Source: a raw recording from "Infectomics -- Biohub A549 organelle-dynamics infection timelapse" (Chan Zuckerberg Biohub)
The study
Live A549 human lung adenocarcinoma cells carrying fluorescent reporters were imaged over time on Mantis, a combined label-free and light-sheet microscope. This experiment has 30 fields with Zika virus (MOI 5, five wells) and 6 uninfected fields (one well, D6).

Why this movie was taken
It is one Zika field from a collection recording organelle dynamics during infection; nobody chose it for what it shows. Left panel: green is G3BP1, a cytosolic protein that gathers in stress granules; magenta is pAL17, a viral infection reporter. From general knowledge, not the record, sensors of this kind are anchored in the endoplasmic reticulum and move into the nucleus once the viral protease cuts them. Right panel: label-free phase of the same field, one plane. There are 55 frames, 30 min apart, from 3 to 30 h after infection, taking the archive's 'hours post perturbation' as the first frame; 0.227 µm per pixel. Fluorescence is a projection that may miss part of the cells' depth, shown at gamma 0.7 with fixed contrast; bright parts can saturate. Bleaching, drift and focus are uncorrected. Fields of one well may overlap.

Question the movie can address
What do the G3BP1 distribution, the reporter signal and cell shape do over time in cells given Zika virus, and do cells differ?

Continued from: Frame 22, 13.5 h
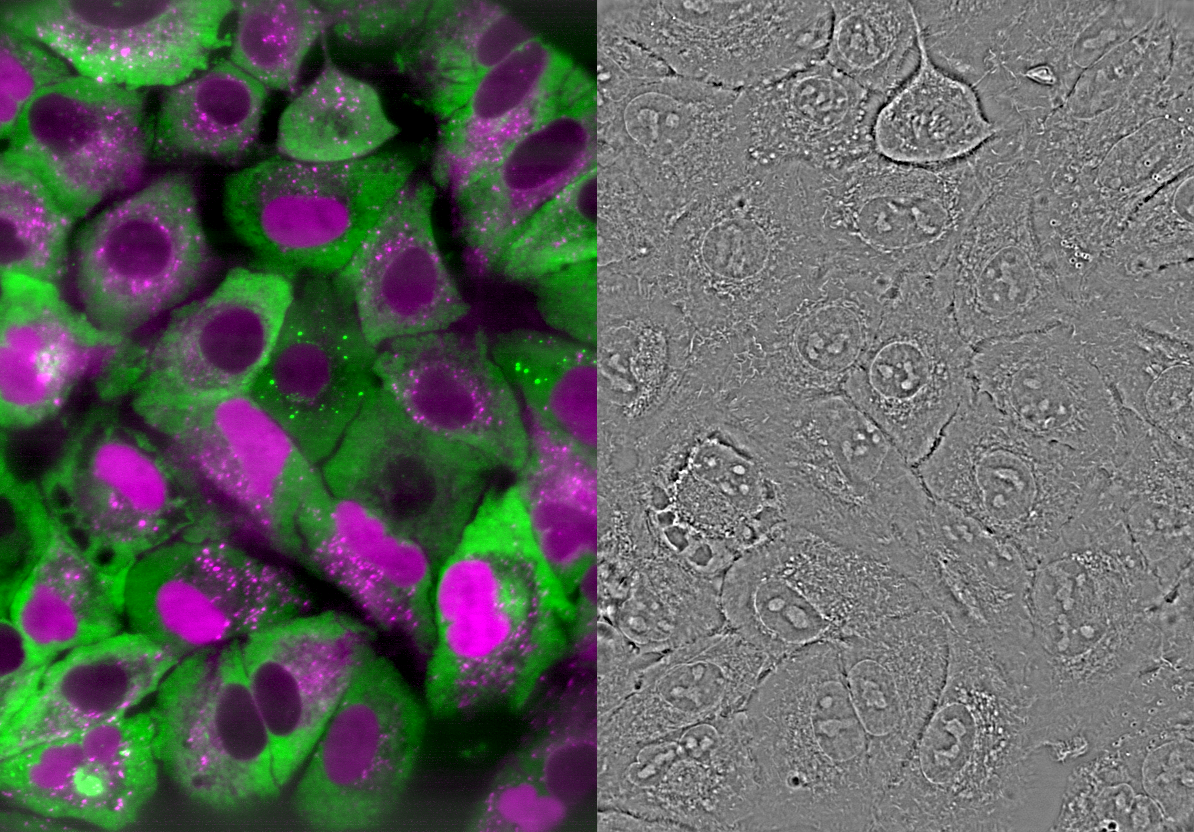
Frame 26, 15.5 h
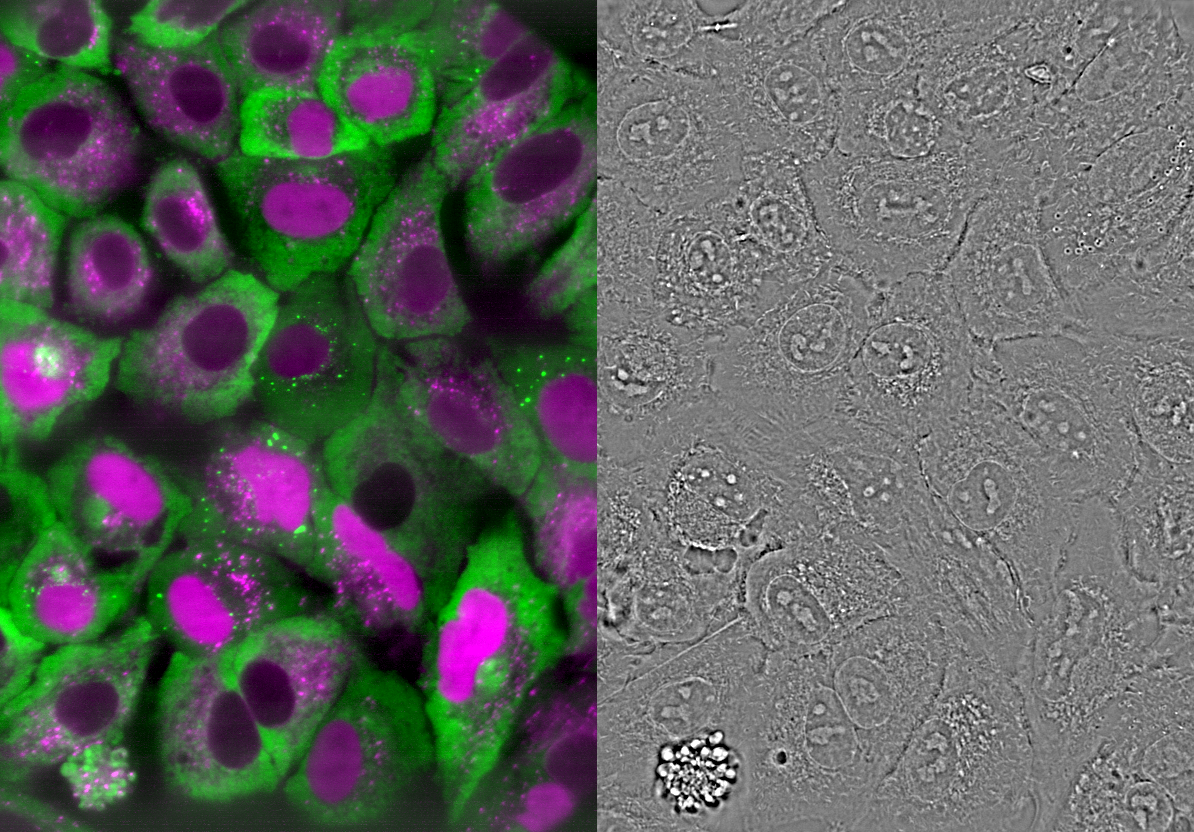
The first cell death now appears. The lower-cluster cell with the folded nucleus and compact G3BP1 mass is still spread at 14.5 h, but by 15 h it has collapsed into a cluster of blebs, which persists at 15.5 h. That is apoptosis-like; unlike the mitotic cells, it does not respread. Viral injury is plausible, but one death cannot establish it.

Stress granules also spread to strong responders. The puncta-rich responder near the lower cluster switches from smooth G3BP1 to many small foci between 14 and 14.5 h, and its left neighbour has them at 14.5 h too. The cell below the first granule-bearing cell follows by 15 h, and fewer, larger foci remain there at 15.5 h, probably through fusion. High protease activity therefore does not exclude granules; they may simply form hours after release begins. A dimmer neighbour shows foci only at 15 h, so its granules are transient.

Division continues. The G3BP1-rich top cell splits by 14 h, and two more cells round and divide between 14.5 and 15 h. The responder's large peripheral spaces shrink, so they were not immediately lethal.

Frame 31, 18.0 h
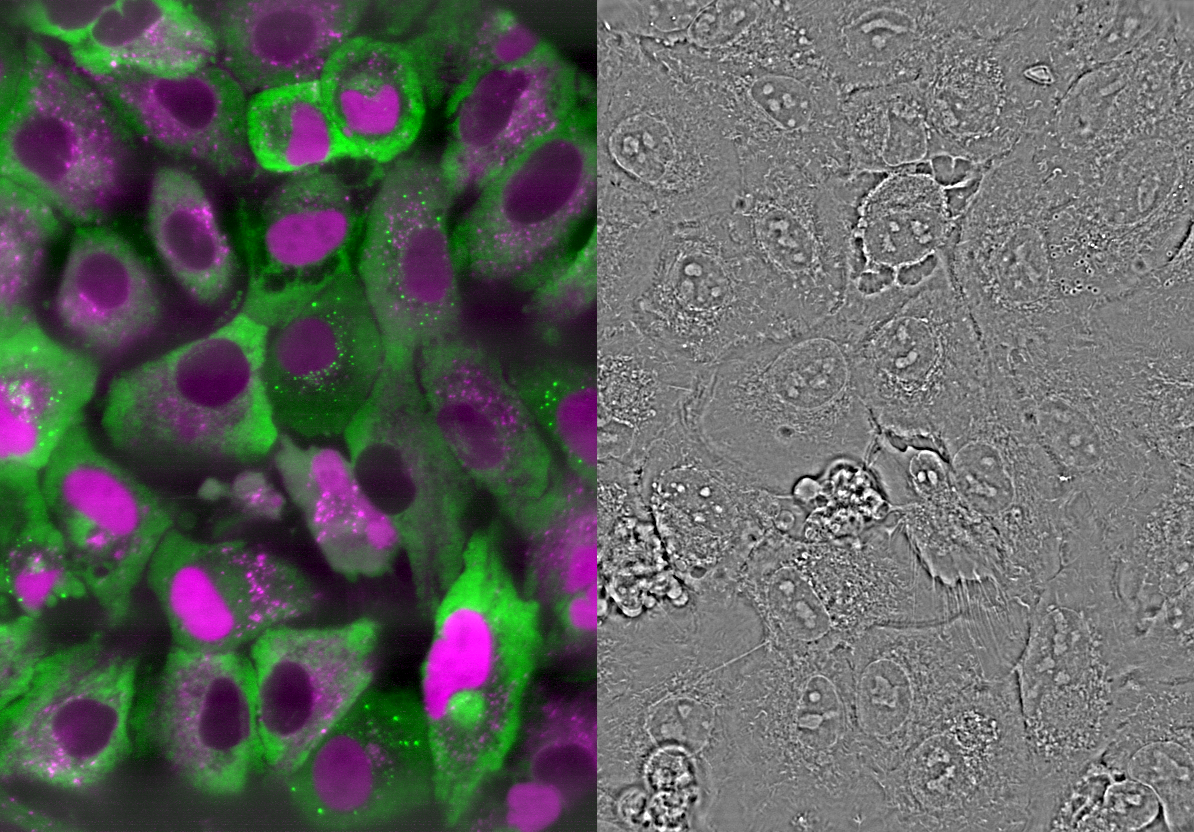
Cell death now reaches strong responders, and in two of them stress granules disappear first. The responder below the first granule-bearing cell and its elongated neighbour carry large G3BP1 foci at 16 h, but the large foci are gone from both by 17 h. A puncta-filled zone meanwhile presses the first responder's nucleus into a crescent; by 17.5 h that cell has blebbed apart. The neighbour contracts by 18 h, its nuclear pAL17 shrinking and its cytoplasm becoming mixed, so it is probably dying. Viral granule suppression or failing energy and RNA metabolism could explain the dissolution. It need not signal imminent death, though: the puncta-rich responder also loses its foci by about 17.5 h, yet stays spread with a bright, intact nucleus.

A left-side cell with a compact perinuclear G3BP1 mass also shrinks and blebs by 18 h. In the border cell, the patch in the nuclear notch tightens into a similar mass, yet the cell stays spread, so this structure is not immediately lethal.

Granules also appear in a lower responder, the former migrant, after transient peripheral gaps, and in an upper cell with modest nuclear pAL17. The first granule-bearing cell keeps its foci and survives, so granule formation alone does not predict death.

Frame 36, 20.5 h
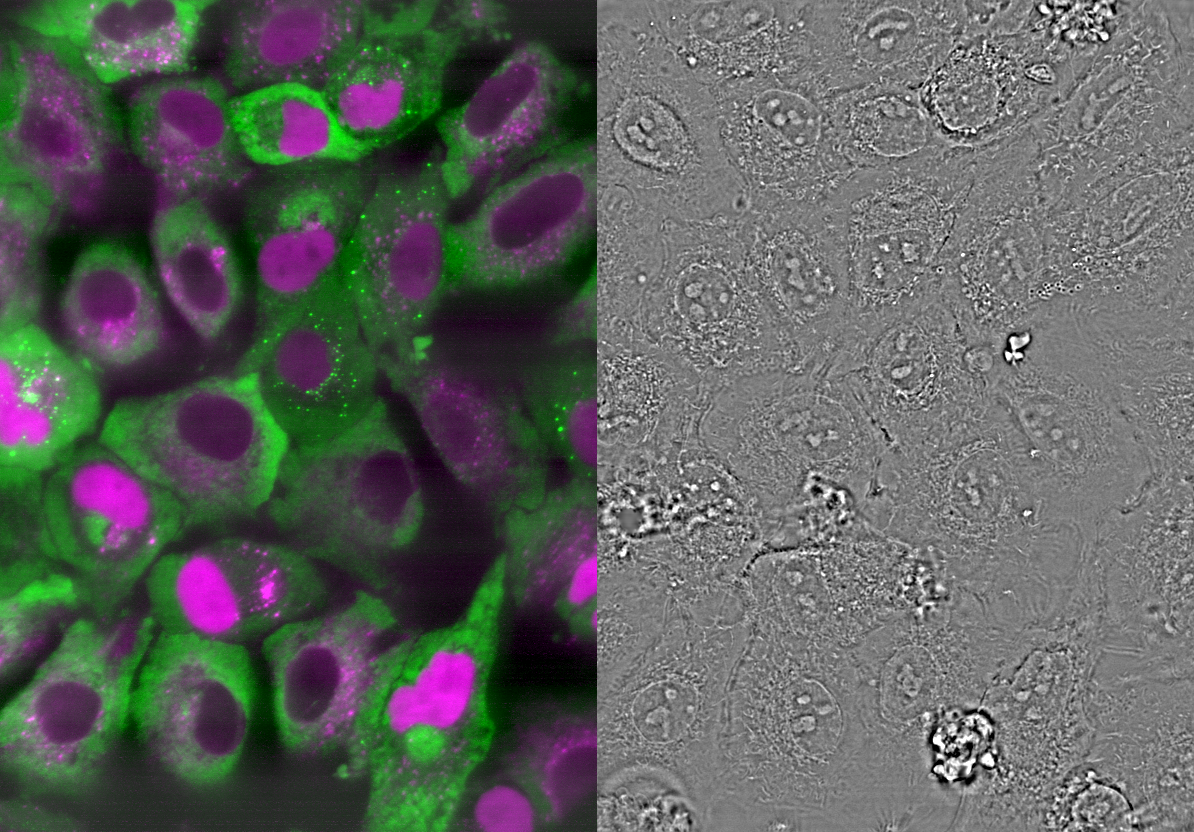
Cell death continues, but granule loss is not a required step: the lower responder still carries G3BP1 foci at 18.5 h and is a blebbed remnant by 19 h, so its collapse is faster than the sampling. The elongated neighbour's suspected death is confirmed as it blebs by 18.5 h, and a dim surviving cell spreads toward the vacated space. The tight pair beside it, dim throughout, finally parts: a gap opens along the seam by 19 h, leaving two cells with one nucleus each. At the island's top, another cell contracts by 19.5 h and fragments by 20 h.

Peripheral spaces again prove reversible. They shrink in an upper responder by 20 h, while the puncta-rich responder develops them at 18.5 h and largely loses them by 20.5 h. Because an outer rim encloses them, vacuoles now seem likelier than retraction gaps, perhaps from swollen endosomes or macropinosomes. In the right-hand cell of the top pair, similar spaces precede G3BP1 foci at 19.5 h, hinting at a shared stress.

The vacuole-recovered upper responder gains a G3BP1 patch beside its notched nucleus, while the border cell survives with its compact mass.

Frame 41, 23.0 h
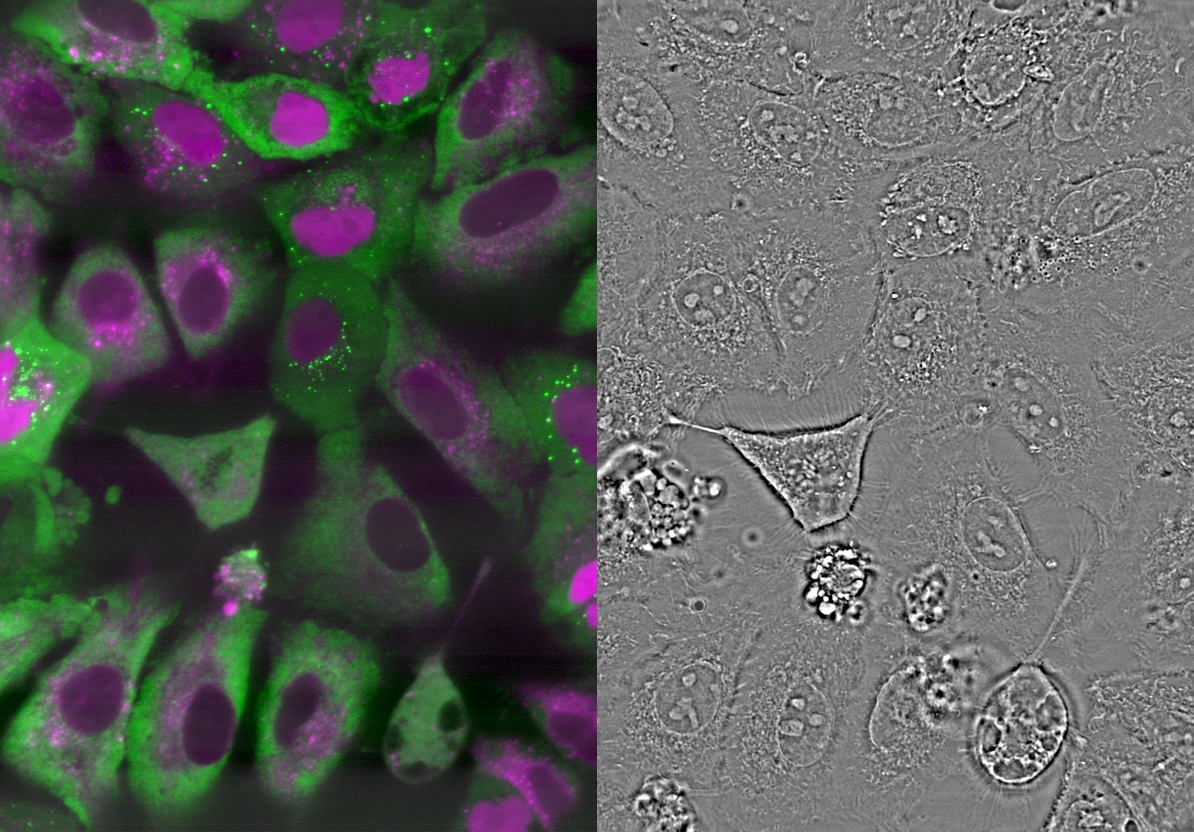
Strong responders now leave their spread state in different ways. The puncta-rich responder contracts by 22 h with pAL17 still nuclear, then blebs by 22.5 h, as in apoptosis. The border cell instead develops peripheral vacuoles by 21.5 h, then abruptly loses nuclear pAL17 by 22 h before shrinking onto a thin tether around large vacuoles, its compact G3BP1 mass no longer distinct by 22.5 h. Its nuclear envelope has probably opened, which fits entry into mitosis or a vacuolating death; it has not blebbed, so its fate is unresolved. A dimmer neighbour beside it rounds by 21.5 h and is two daughters by 22 h, so mitosis is still running here.

The left-hand responder with a perinuclear G3BP1 patch also fragments by 23 h. In the upper trio responder, by contrast, the patch that is intact at 22.5 h has scattered into fine specks and a few cytoplasmic foci by 23 h, while the cell stays spread: these structures can dissolve without immediate death. A granule-bearing cell with modest nuclear pAL17 blebs by 21 h, while an upper-left cell forms granules and the first granule-bearer survives.

One dim-reporter cell contracts by 23 h, its G3BP1 spreading through the former nucleus: mitosis or early death, unresolved.

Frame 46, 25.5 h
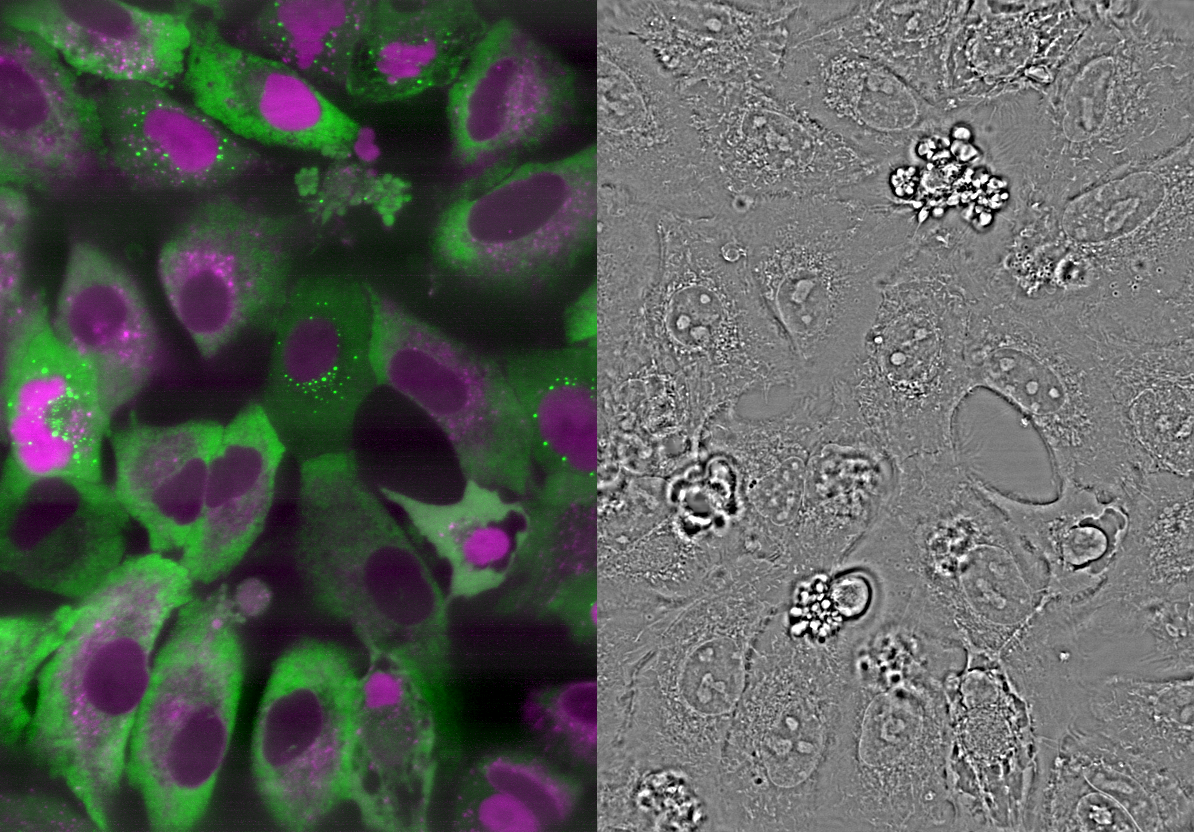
The unresolved contracting cell was dividing: it is a sphere at 23.5 h, two daughters by 24 h, and these spread against each other with dim nuclear pAL17. Low-reporter cells can therefore still proliferate amid dying neighbours.

The border cell also probably divides. Its vacuolated body separates into two main pieces by 23.5 h, which respread by 24 h, still joined by a thin strand in phase, and regain compact pAL17-positive bodies, probably nuclei, the lower one clearly only by 25 h. Loss of nuclear reporter at 22 h thus fits mitotic envelope breakdown, with re-import afterwards. The division looks abnormal, though: the daughters are unequal, the upper nucleus is small and the lower body stays vacuolated, so fragmentation is not excluded.

The upper trio responder, its perinuclear patch already dispersed and a few G3BP1 foci in its cytoplasm, remains spread at 24 h but has blebbed apart by 24.5 h, an abrupt, apoptosis-like collapse. The first granule-bearer still survives, while the bright left responder keeps G3BP1 foci within its deeply indented nucleus, showing that granules and strong reporter release can coexist for hours.

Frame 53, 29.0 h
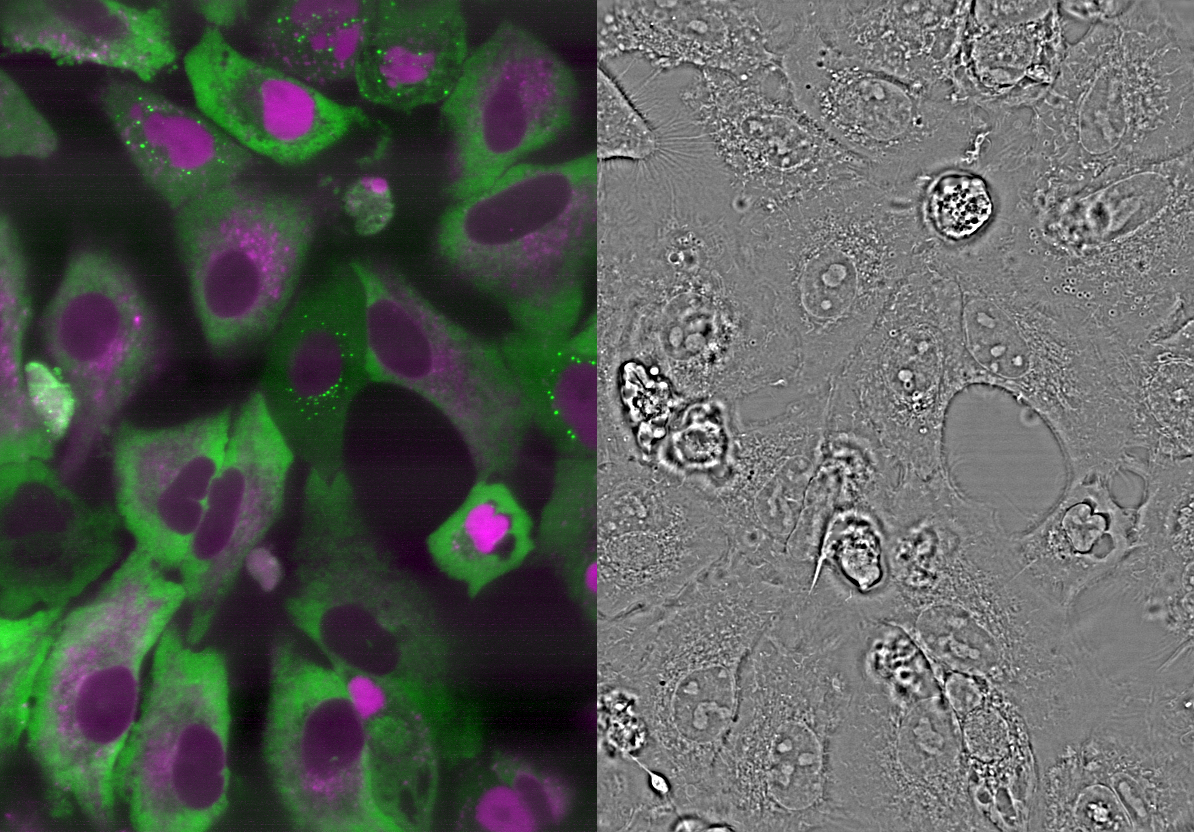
The bright left responder dies without first dissolving its stress granules. Its G3BP1 foci and lobed, pAL17-rich nucleus persist at 27 h; by 28 h the cell has collapsed into blebs, with G3BP1 clumped and the nuclear reporter lost, probably as the nucleus breaks down. By 29 h the blebs have merged into a smoother remnant. Such consolidation also turns the upper trio responder's blebs into a vacuole-filled sphere; neither cell recovers.

Granules remain compatible with survival: the first granule-bearer keeps a perinuclear crescent of foci, and a top-edge responder gains many.

The dim daughters stay paired, their nuclei indenting around a growing G3BP1-rich spot. This is probably cytoplasm at their shared border, perhaps centred on a midbody, rather than a stress granule. The border cell's presumed daughters also survive: the upper one rounds up around a lobed, bright nucleus, while the lower one's large vacuoles shrink. By 29 h an upper-left edge cell abruptly contracts onto retraction fibres: mitosis or early death, unresolved.

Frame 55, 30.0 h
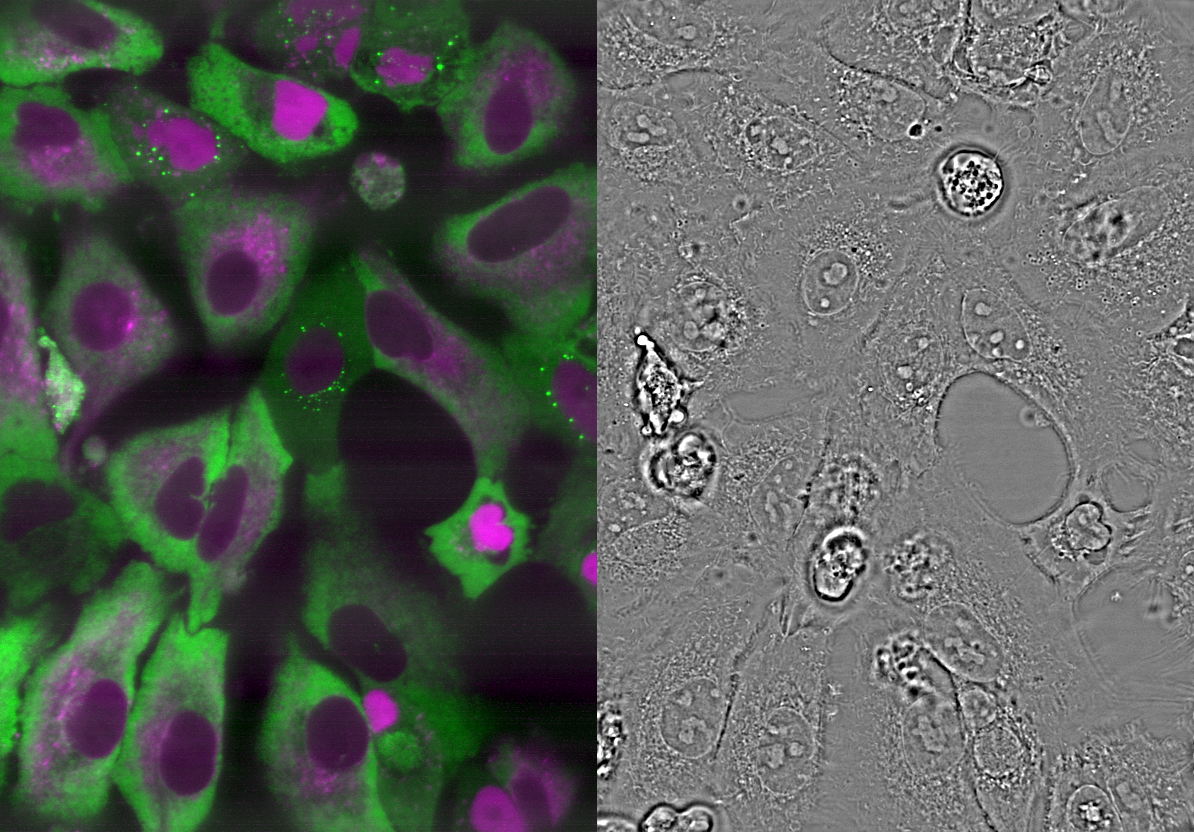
The upper-left edge cell was not dying. Its contraction reverses within 30 min, and by 29.5 h it is spread around an intact, indented nucleus with pAL17 puncta beside it; nucleoli are clear by 30 h. That speed matches post-mitotic respreading earlier, but no sister is identified, so a transient contraction remains possible.

Dead cells meanwhile lose their contents. The upper trio responder's sphere keeps its vacuoles while its last pAL17 patch fades, and a small remnant near the dim daughters nearly vanishes in fluorescence although a body remains in phase. Membrane leakage is likely, as in secondary necrosis, though that remnant may have left the imaged depth.

Between the dim daughters, the G3BP1 spot thins into a branched line, supporting cytoplasm squeezed between nuclei over a granule. The border cell's upper presumed daughter survives as its perinuclear spaces shrink, and the first granule-bearer keeps its foci, its nuclear pAL17 now fainter but still above its cytoplasm. The movie thus ends with divergent fates: persistent granules in the cells followed closely came after some reporter release, however weak, but neither release nor granules fixed whether or when a cell died.

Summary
Zika virus makes a polyprotein at the endoplasmic reticulum, and its protease probably frees pAL17 to enter nuclei. G3BP1 is diffuse in the cytosol unless stalled translation condenses it into stress granules. At 3 h the cells were spread, with smooth G3BP1 and only a faint nuclear reporter haze. From about 6.5 h a minority gained nuclear pAL17, and by 13.5 h several nuclei were far brighter than their neighbours', some beside notches or puncta-filled zones. Stress granules appeared first at 13 h, in a cell whose faint nuclear reporter had risen about threefold, and from 14.5 h in strong responders. Peripheral vacuoles came and went. From 15 h cells, including many strong responders, collapsed into apoptosis-like blebs, usually between consecutive time points. Division continued meanwhile, including a low-reporter cell that divided at 23.5–24 h. The border cell probably divided abnormally around then. At 30 h dim-reporter cells predominated, alongside a few bright survivors, granule-bearing cells and vacuole-filled remnants.

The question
The movie answers this partly. It shows clearly that cells differ: nuclear reporter rises strongly in some, weakly in others and not at all in a few (9.5 and 13.5 h), and G3BP1 is diffuse, in scattered foci or in a compact perinuclear mass (13.5 and 20.5 h). Cells spread, round to divide, vacuolate or bleb (9.5, 13.5, 23 and 30 h). In the closely followed cells, reporter release preceded lasting granules by hours, including in the first granule-bearer; brief foci also appeared in a dim-reporter cell. Granules then persisted, dissolved or outlasted the cell, so no fixed sequence leads to death. In two overlapping uninfected fields from the same experiment, nuclei did not become lastingly bright, G3BP1 foci stayed at background and blebbing was rare, whereas another Zika well repeated reporter gain, granules, masses and death. Infection is therefore the likely cause at field level. It remains unproven for single cells, because infection is not independently marked and reporter gain could partly reflect expression, import or mitotic mixing.

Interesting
1. The first granule-bearer held G3BP1 foci from 13 to 30 h. Its nuclear pAL17 was faint, but rose from below to about three times its cytoplasm between 8 and 12 h, before the foci, and declined after about 21 h. A slow or restrained infection now fits better than an uninfected bystander; the sequence is measured, the cause a guess. Staining for double-stranded RNA, phospho-eIF2α and a second granule marker, with PKR knockout, would test it.

2. Compact G3BP1 masses formed in or beside nuclear notches before several deaths (15, 18 and 23 h), although the border cell outlived its own by hours and the upper trio responder's dispersed by 23 h, before that cell died. They may be viral replication compartments, where G3BP1 has been found with Zika double-stranded RNA (PMC6613768), or aggregates. I am moderately confident of the association, less of its meaning. Correlative electron microscopy and NS3 or double-stranded RNA staining would distinguish them.

3. Large peripheral vacuoles often shrank within hours (13.5–15.5 and 18.5–20.5 h). I am fairly sure of this reversibility, but not that they are vacuoles rather than retraction gaps. Dextran uptake and endosomal or ER markers, with and without virus, would identify them.

